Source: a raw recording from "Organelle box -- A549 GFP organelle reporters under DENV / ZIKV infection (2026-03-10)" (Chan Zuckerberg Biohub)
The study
Live A549 human lung adenocarcinoma cells, each well carrying one GFP-tagged organelle marker, were imaged in 3D every 6 hours on a spinning-disk confocal. Two wells per marker were left uninfected, one received Dengue virus and one Zika virus. The collection allows organelles and cell shape to be compared across these conditions over time.

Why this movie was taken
It is one field of an uninfected control well (B2), one of 31 control fields with this marker. Nobody chose it for what it shows. Left panel: GFP-tagged H2BC21, a chromatin marker, as a maximum projection that may not span the cells' whole depth; gamma 0.7, fixed contrast, and the brightest parts can saturate. Right panel: the same field in label-free phase reconstructed from brightfield, one plane. Scale 0.353 µm per pixel. There are only 4 frames, at 0, 6, 12 and 18 h after the first frame, so cells can move, divide or detach unseen between them. No correction for bleaching, drift or focus was added. Fields of one well may overlap and are not independent replicates.

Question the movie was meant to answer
Without virus, what do the number, position, shape and chromatin appearance of nuclei, and the cells seen in phase, look like at each time point, and what, if anything, differs between frames?

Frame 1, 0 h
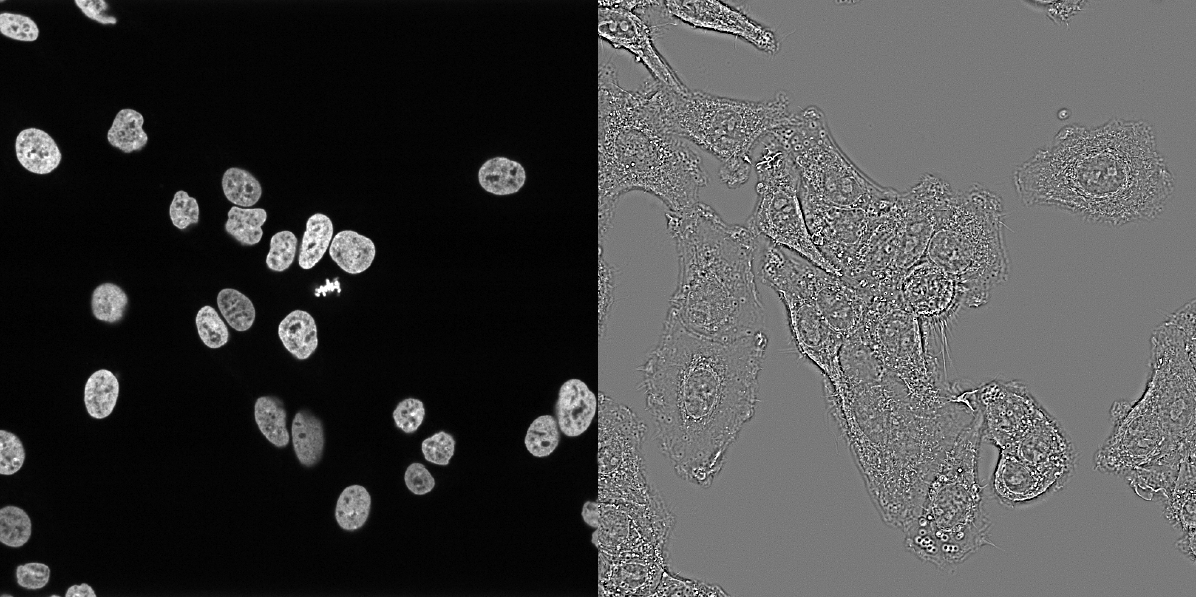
These A549 cells are growing as a sparse epithelial culture, with spread islands and single cells on open substrate. Each carries GFP-tagged H2BC21, an H2B histone built into nucleosomes, so the signal reports where DNA is packed: dense heterochromatin is bright, while nucleoli, poor in chromatin, appear as dark holes. When a cell enters mitosis, its chromatin condenses into compact chromosomes. Without virus, the series sets the baseline for nuclear number, shape and chromatin texture against which Dengue and Zika wells can be compared.

The population is mostly in interphase: about 30 nuclei, some cut by the field edge, are smooth ovals with mottled chromatin and nucleolar gaps. Several in the central island are lobed or indented, which is common in cancer lines and may also reflect crowding; the frame alone cannot say which. Their differing brightness could reflect reporter expression, DNA content or depth.

One cell in that island is dividing. Its chromosomes form a compact, ragged, very bright mass inside a rounded cell body, with no separated sets, which fits prometaphase or metaphase. Fine strands beside it at the island's free edge are probably retraction fibres left as a cell edge withdrew. The culture is therefore cycling, and neighbouring cells remain flat and attached.

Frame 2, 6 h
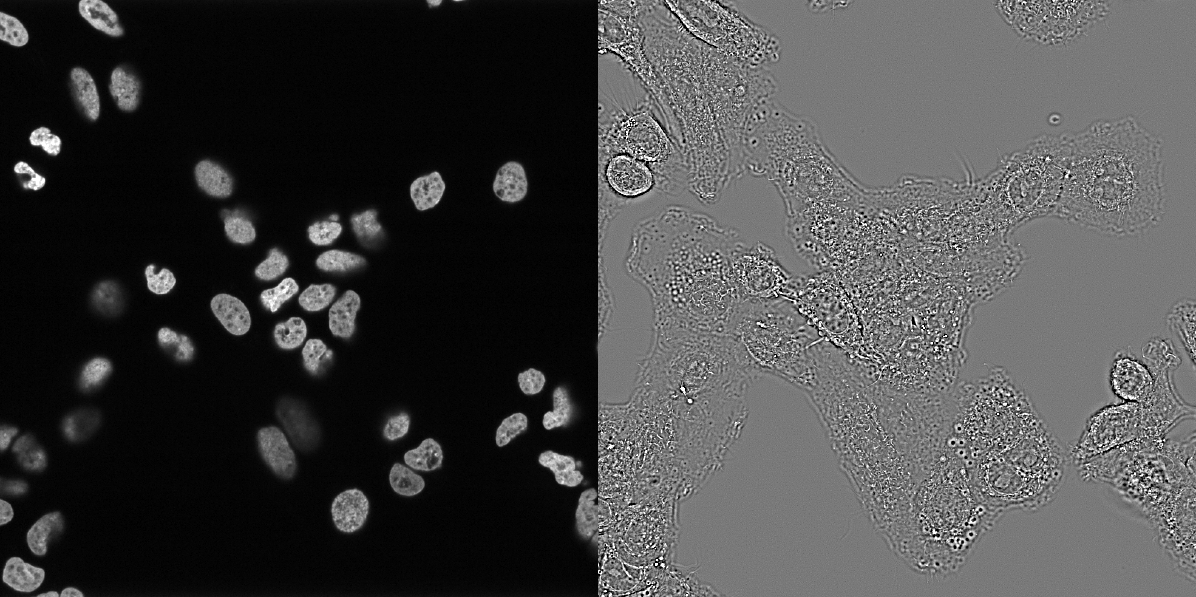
The culture is still proliferating and rearranging: nuclei rise from about 30 to about 45. A549 cells typically double in about a day, so division alone would add fewer than ten in 6 h; some nuclei probably entered at the field edges.

The mitotic cell has left mitosis, its condensed chromosomes and rounded body gone. Its daughters are probably among the island's smaller nuclei, but the gap hides which. Near the left edge, where one large bright nucleus lay before, two compact, bright nuclei of about 100 µm² lie about 14 µm apart. The lower one, with a hole, sits inside a rounded cell; the upper is in a partly flattened cell pressed against it. They fit sister nuclei reforming in telophase or early G1, with chromatin still decondensing. In the right-hand cluster two large nuclei have given way to several smaller ones, two of them in rounded-up cells but with mottled interphase chromatin; recent division is likely, entry from outside possible.

Cells have also spread and moved, linking the formerly isolated cell at right to the island through a neighbour that could be its sister or a migrant. The compact three-nucleus cluster below has flattened onto the island's tip. More nuclei are notched, dumbbell-shaped or budded, perhaps from recent division or squeezing; without virus, this belongs to the baseline. Dim, textureless nuclei are probably out of focus, so they do not show chromatin loss.

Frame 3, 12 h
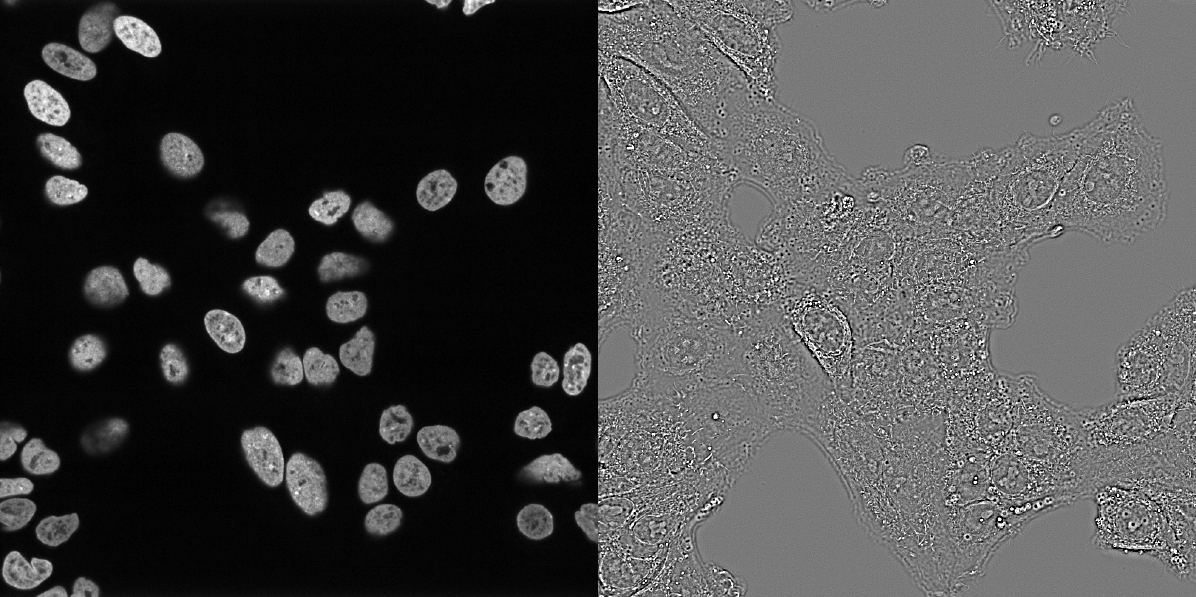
The cells have spread into one connected epithelial sheet, which with its neighbours covers nearly three-quarters of the field, up from a little over 60%. The channel between the left-hand cells and the central island has closed to a small gap, and the near-contact with the right-hand cluster has widened into a thin bridge. Actin-driven lamellipodia and new cell-cell junctions probably drive this, but neither is labelled.

The compact pair near the left edge has probably become two larger ovals with mottled chromatin, from about 100 to about 160 µm² each, and the rounded cell holding one of them has flattened. This supports the earlier reading of sister nuclei entering G1, where chromatin decondenses and nuclei swell by importing protein.

Nuclear number rises only slightly, to the high forties, and no mitotic figure is visible. In the lower cluster, two small nuclei lie where one large round nucleus was, probably an unseen division. The two elongated nuclei side by side in the lower island are now the largest in the field, about 270 and 285 µm² against a median near 160 µm². Growth toward G2 could enlarge them, but one was out of focus at 6 h, so their brightening cannot be read as DNA content.

The hooked and dumbbell nuclei in the left part of the island have probably become the smoother ones now in their places, suggesting that some distortion is reversible, perhaps as cells flatten; focus may contribute.

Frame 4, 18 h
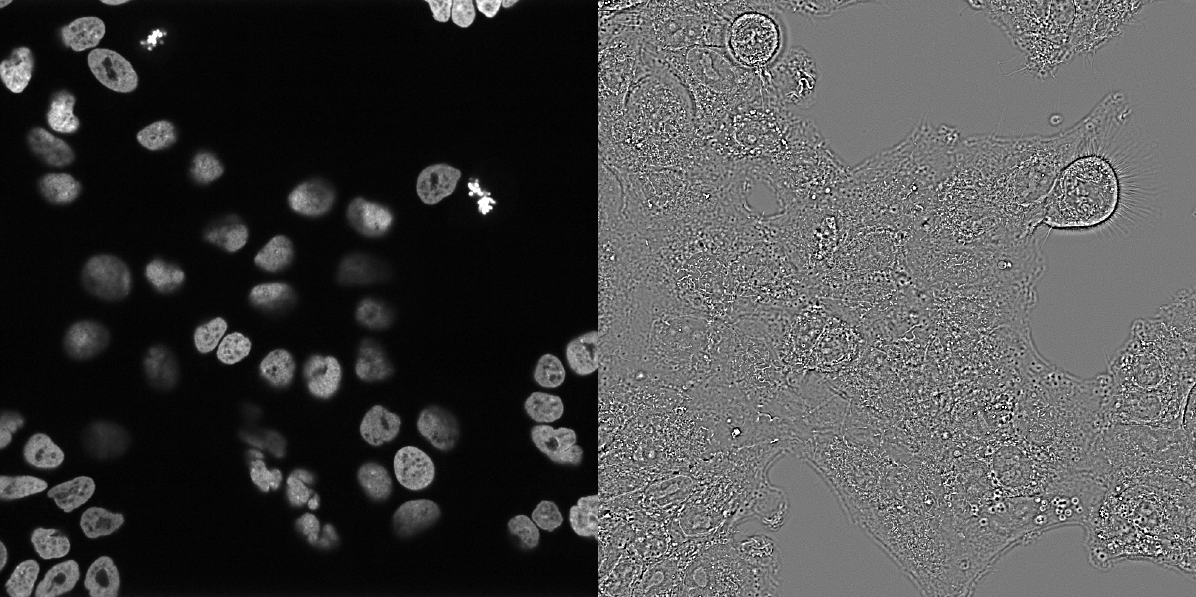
The culture keeps dividing as its sheet spreads, with nuclei now close to 60 and cells covering about 80% of the field. Two cells are in mitosis, both rounded, their chromatin condensed into ragged, very bright masses. The cell at the right-hand tip, flat at 12 h, has rounded up; retraction fibres radiate from it, probably keeping it anchored to its old footprint. Its chromosomes form two unequal clumps joined by a narrow neck, the other cell's a single clump with stray chromosomes around it. Neither figure shows clearly separated chromosome sets, so prometaphase or metaphase fits best, though early anaphase cannot be excluded at the tip.

Other divisions probably completed unseen: the oval, bright-rimmed central nucleus is replaced by two smaller adjoining ones, and a round nucleus in the right-hand cluster by a small pair. The large nucleus in the upper island probably gave two that have moved apart.

Where two large elongated nuclei lay in the lower island, there are now at least three lobed, partly fragmented ones, with dimmer bodies next to them. The phase image shows flat cells there without obvious blebbing, which favours faulty mitosis over apoptosis, but the gap prevents proof. This happened without virus. Several blurred central nuclei probably lie outside the sampled focus, not losing chromatin.

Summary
Uninfected A549 cells spread, join neighbours and divide, so their chromatin cycles between decondensed interphase and condensed mitotic states, which H2BC21 in nucleosomes reports. At 0 h, islands and single cells cover a little over half the field and hold about 30 nuclei, mostly mottled ovals with nucleolar gaps, and one cell is in mitosis. By 6 h that mitosis has ended and about 45 nuclei are present. A compact bright pair, the lower one inside a rounded cell, fits sisters leaving mitosis. By 12 h the pair is larger (about 100 to 160 µm² each) and mottled, as expected when chromatin decondenses in G1. Most islands have merged into one connected sheet, with nuclei in the high forties. By 18 h nearly 60 nuclei are present, cells cover about 80% of the field, and two rounded cells are in mitosis, one at the sheet edge with radiating retraction fibres. Division probably accounts for much of the rise, with entry across the field edges adding to it. Most divisions fell unseen between frames.

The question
The movie answers this partly. All four frames show uninfected nuclei that are mostly oval and mottled with nucleolar gaps, inside mainly flat, attached cells. Their number rises throughout, but so does the area the cells cover, so nuclei per covered area increase mainly in the first 6 h. Condensed mitotic chromatin is clear at 0 and 18 h, and reforming sister nuclei are likely at 6 h. Notched and budded nuclei stand out at 6 h, and lobed, fragmented ones at 18 h, so abnormal shapes occur without virus; two other uninfected fields, one from each control well, also contain lobed and budded nuclei. Six-hour gaps prevent reliable tracking of lineages, deaths or migration. Blurred nuclei cannot be scored for chromatin texture, focus changes prevent brightness from measuring DNA content, and one field cannot give the control's variability.

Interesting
1. Two large nuclei lie side by side in the lower island at 0 to 12 h, with no obvious cell border between them in phase, and are the largest in the field at 12 h; at least three lobed, partly fragmented nuclei occupy the site at 18 h. A binucleate cell may have undergone multipolar mitosis, which is known in tetraploid cells [PMC3208627], or mitotic slippage. I am moderately sure the nuclei became abnormal, much less sure why. Imaging every 5 minutes with membrane and tubulin markers would test it.

2. Notched and dumbbell nuclei at 6 h give way to smoother ones by 12 h. Nuclei may recover from squeezing or from mitosis; replacement by other cells is also possible. Confidence is low. Track nuclei in 3D, with lamin labelling and myosin inhibition.

3. Refractile round vesicles cluster in lower-island cells in every frame. They could be lipid droplets, lamellar bodies or vacuoles. Their presence is fairly certain, their identity unknown. BODIPY, ABCA3 and LAMP1 labelling would distinguish them, which matters because dengue capsid protein accumulates on lipid droplets [PMC2760139].

